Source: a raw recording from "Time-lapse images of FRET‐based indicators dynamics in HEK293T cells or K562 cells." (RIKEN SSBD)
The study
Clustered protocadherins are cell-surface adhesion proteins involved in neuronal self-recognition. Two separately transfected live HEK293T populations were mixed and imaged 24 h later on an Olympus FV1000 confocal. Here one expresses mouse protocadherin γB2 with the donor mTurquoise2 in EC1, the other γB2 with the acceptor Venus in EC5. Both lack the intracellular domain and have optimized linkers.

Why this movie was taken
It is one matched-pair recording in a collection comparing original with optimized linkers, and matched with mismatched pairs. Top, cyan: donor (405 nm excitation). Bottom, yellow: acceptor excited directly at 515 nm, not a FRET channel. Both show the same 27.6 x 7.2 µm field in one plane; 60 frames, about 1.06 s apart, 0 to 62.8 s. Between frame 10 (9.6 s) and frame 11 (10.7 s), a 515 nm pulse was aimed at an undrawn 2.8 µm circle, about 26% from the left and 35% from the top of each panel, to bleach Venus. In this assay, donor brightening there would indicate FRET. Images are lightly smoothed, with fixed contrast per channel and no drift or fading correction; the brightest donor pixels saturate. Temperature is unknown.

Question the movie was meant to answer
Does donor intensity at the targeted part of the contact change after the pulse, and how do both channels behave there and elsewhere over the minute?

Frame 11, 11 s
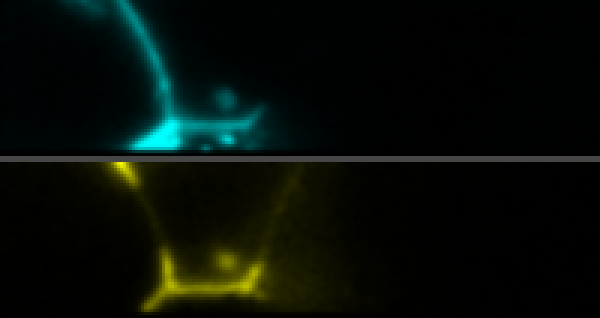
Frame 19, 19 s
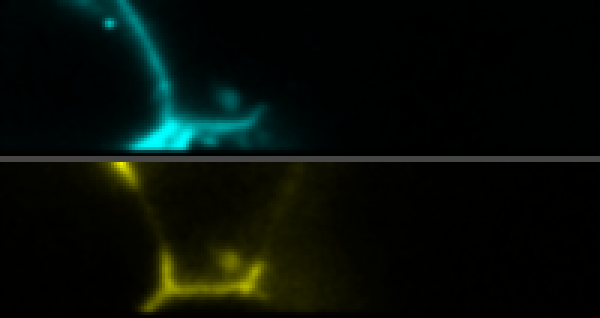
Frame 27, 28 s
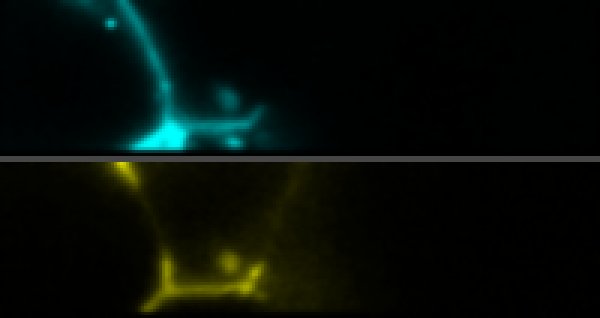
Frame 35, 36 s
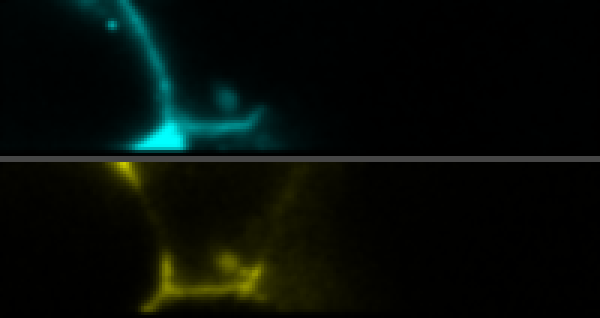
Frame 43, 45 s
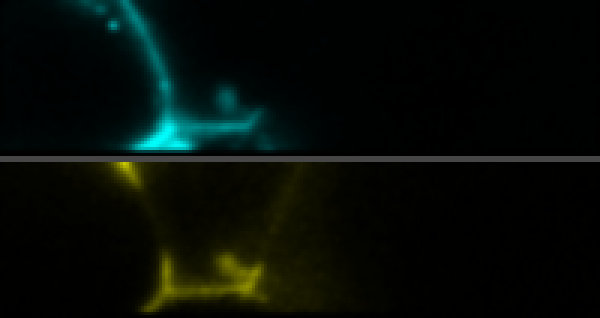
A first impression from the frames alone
Dequenched donor fades faster than donor that keeps its acceptor. Earlier notes put donor in the gap at about 1.28 times its pre-pulse level just after the pulse and about 0.91 at the end, a loss of roughly 29%. Unbleached stretches lose only 13-19%. Ordinary fading common to the whole contact cannot explain both. Established photophysics offers an explanation: FRET shortens the donor's excited state and so protects it from bleaching, and slow Venus fading elsewhere should also dequench donor there. As a rough inference, with E about 0.22 and Venus halving, a 0.71 survival in the gap becomes about 0.77 under protection (0.71 to the power 0.78). Dequenching of about 1.14 then brings it to about 0.87, close to the slower fading seen. The decay could therefore be a second, independent sign of FRET. A rival reading is that some of the jump is a reversible light effect on mTurquoise2 that relaxes over tens of seconds.

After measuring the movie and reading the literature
Donor dims slightly faster where acceptor is bleached
In one cell contact, donor dye in a spot stripped of its acceptor dimmed slightly faster than donor beside it, most likely because acceptor outside the spot was also slowly fading and releasing its donors, although the controls needed to prove this are missing.

The controls that would settle the cause are missing: there is no donor-only cell given the same pulse, and neither mismatched recording keeps a clean unbleached stretch for the full minute.

When Venus is bleached in part of a protocadherin contact, donors there brighten. The first reader saw that this donor then fades faster than its neighbours, and invoked both FRET protection of the donor and gradual dequenching outside the target.

What is seen: in the main movie the gap donor jumps 1.27-fold and keeps 73-79% of that level, while unbleached stubs keep 71-92% depending on band and background. The pooled stub/gap ratio is 1.06-1.07. Four of six matched recordings, this one included, show the sign, two of them under both normalisations. One is unresolved. One shows the opposite, with its membrane drifting from the measured band.

What is inferred: in three other clean γB2 contacts the gap donor does not fade at all, but stub donor rises 4-13% in 5 of 5 segments as Venus falls. A model using only each movie's FRET jump and Venus trace gives end ratios of 1.06, 1.06, 1.06 and 1.08; observed 1.07, 1.06, 1.06 and 1.10. Protection adds little where nothing fades. So dequenching is the likelier main cause, at about 65%.

Several measurements go against that reading. In 190417_02 acceptor-free donor membrane rises as much as the stub, so donor rise is not specific to FRET there; only 190330_02 shows stubs rising while acceptor-free donor falls. The effect starts later than predicted in three movies, and immediate stub brightening is smaller than predicted in all four. Mismatched 190330_02 reads 0.99 in its clean stub but 1.03 with every stub column. The main upper stub exceeds both models, and the lower one falls at or below dequenching alone.

Protection must exist as physics, but its expected 0.02-0.04 is lost in the disagreement between the stubs. The before/after slope inside the gap leans against it without deciding. The fading is therefore not a usable second measure of FRET. A relaxing light effect on the donor is unlikely: no jump in either mismatched movie, and no loss of the jump in three clean matched ones.

Why only this matched recording loses a quarter of its gap donor is unsettled; the membrane shifts and broadens. This is a single plane, so defocus or movement could contribute; no projection is involved, but the crop leaves few upper-stub rows.

The source paper plots donor and Venus in the target, with no inside/outside comparison in the passages read. Donor rise as acceptor bleaches is published for mTurquoise2 (PMC5607329), and protection is the principle of photobleaching FRET (PMC6338835). Nothing new in mechanism remains; the caution is that unbleached contact may not be a neutral fading reference.

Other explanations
1. FRET photoprotection as a measurable contributor (about 10%). For: established physics; main upper stub lies nearer this prediction. Against: it adds only 0.02-0.04; the lower stub (0.79-0.85) lies below it (0.85-0.89); three clean movies show no net gap fading. Gap slope before the pulse: observed 0.0012-0.0035 /s by band, predicted 0.0009-0.0015 without and -0.0004 to 0.0001 with protection; fit errors 0.0012-0.0017 make this inconclusive, leaning against.

2. Movement, defocus, or delivery of donor differing along the contact (about 25% as main cause). For: acceptor-free donor changes by -14% to +6% in the larger clean regions; main membrane shifts and broadens; one matched movie has the opposite sign. Against: same sign and near-predicted size in 4 clean matched movies.

3. Reversible light effect on mTurquoise2 or a cyan Venus photoproduct that relaxes (under 5%). For: CFP and Cerulean brighten after yellow-exciting light (PMC3072413). Against: 0 of 2 mismatched movies show a jump (1.010, 0.982); 0 of 3 clean matched movies lose the jump; main decay does not slow (0.0053 early, 0.0061 late).

4. Lateral exchange of bleached and unbleached molecules (about 5%). Against: main gap Venus falls 0.15 to 0.09 rather than recovering.

5. Background choice: changes the size, and nearly removes it for the main upper stub.

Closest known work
Nearest: PMC5607329 (opened, passages). Same donor: mTurquoise2 fusions show donor increasing as the acceptor photobleaches, and it states that FRET changes photobleaching rates. Differs: intramolecular tandems, not a between-cell contact with a local pulse. What is left as new is only the setting, with no new mechanism.

PMC6338835 (opened, passages): photobleaching-FRET principle, that an acceptor slows donor bleaching and that acceptor bleaching complicates it; its own data use Dronpa switching.

PMC2571114 (opened, passages): correction software; FRET protects the donor from photobleaching, with a small practical correction.

PMC6023872 (opened, passages): FRET improves donor photostability in single-molecule tracking.

PMC3072413 (opened, passages): CFP and Cerulean brighten after yellow-exciting light; mTurquoise2 not mentioned in the passages read.

PMC8593154 (opened): source paper; no such comparison in what I read.

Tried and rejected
- Local flank background: unstable beside bright bodies and the frame edge.
- Second contact, vesicle, saturated wedge as references: contaminated or saturated.
- Pre- versus post-pulse gap slope as a protection test: error near 0.0015 /s, too coarse.
- Late stubs of mismatched 190415_01 and chimera 190415_01: bright body enters (up to 1.67), discarded.
- Stub of chimera 190330_01: acceptor falls 0.88 to 0.35 as the membrane drifts; discarded, though its sign goes against the claim.
- Early window (frames 21-28): matched 0.995-1.010, no power against mismatched.
- Acceptor-free donor as a fading reference: main only wedge-edge regions (0.86, 1.29), 190417_02 1.06 and 0.95-0.97, 190330_02 0.89-0.90, mismatched 190415_01 1.02-1.03, mismatched 190330_02 0.88-0.89; several small regions contaminated (0.50-1.29). It does not give one common fading rate.
- Processing: single-plane, no projection. Smoothing blends the gap edges, so the core was used. Display saturation excluded by mask. The crop leaves only about 5 rows of upper stub, so excerpting could affect that value.

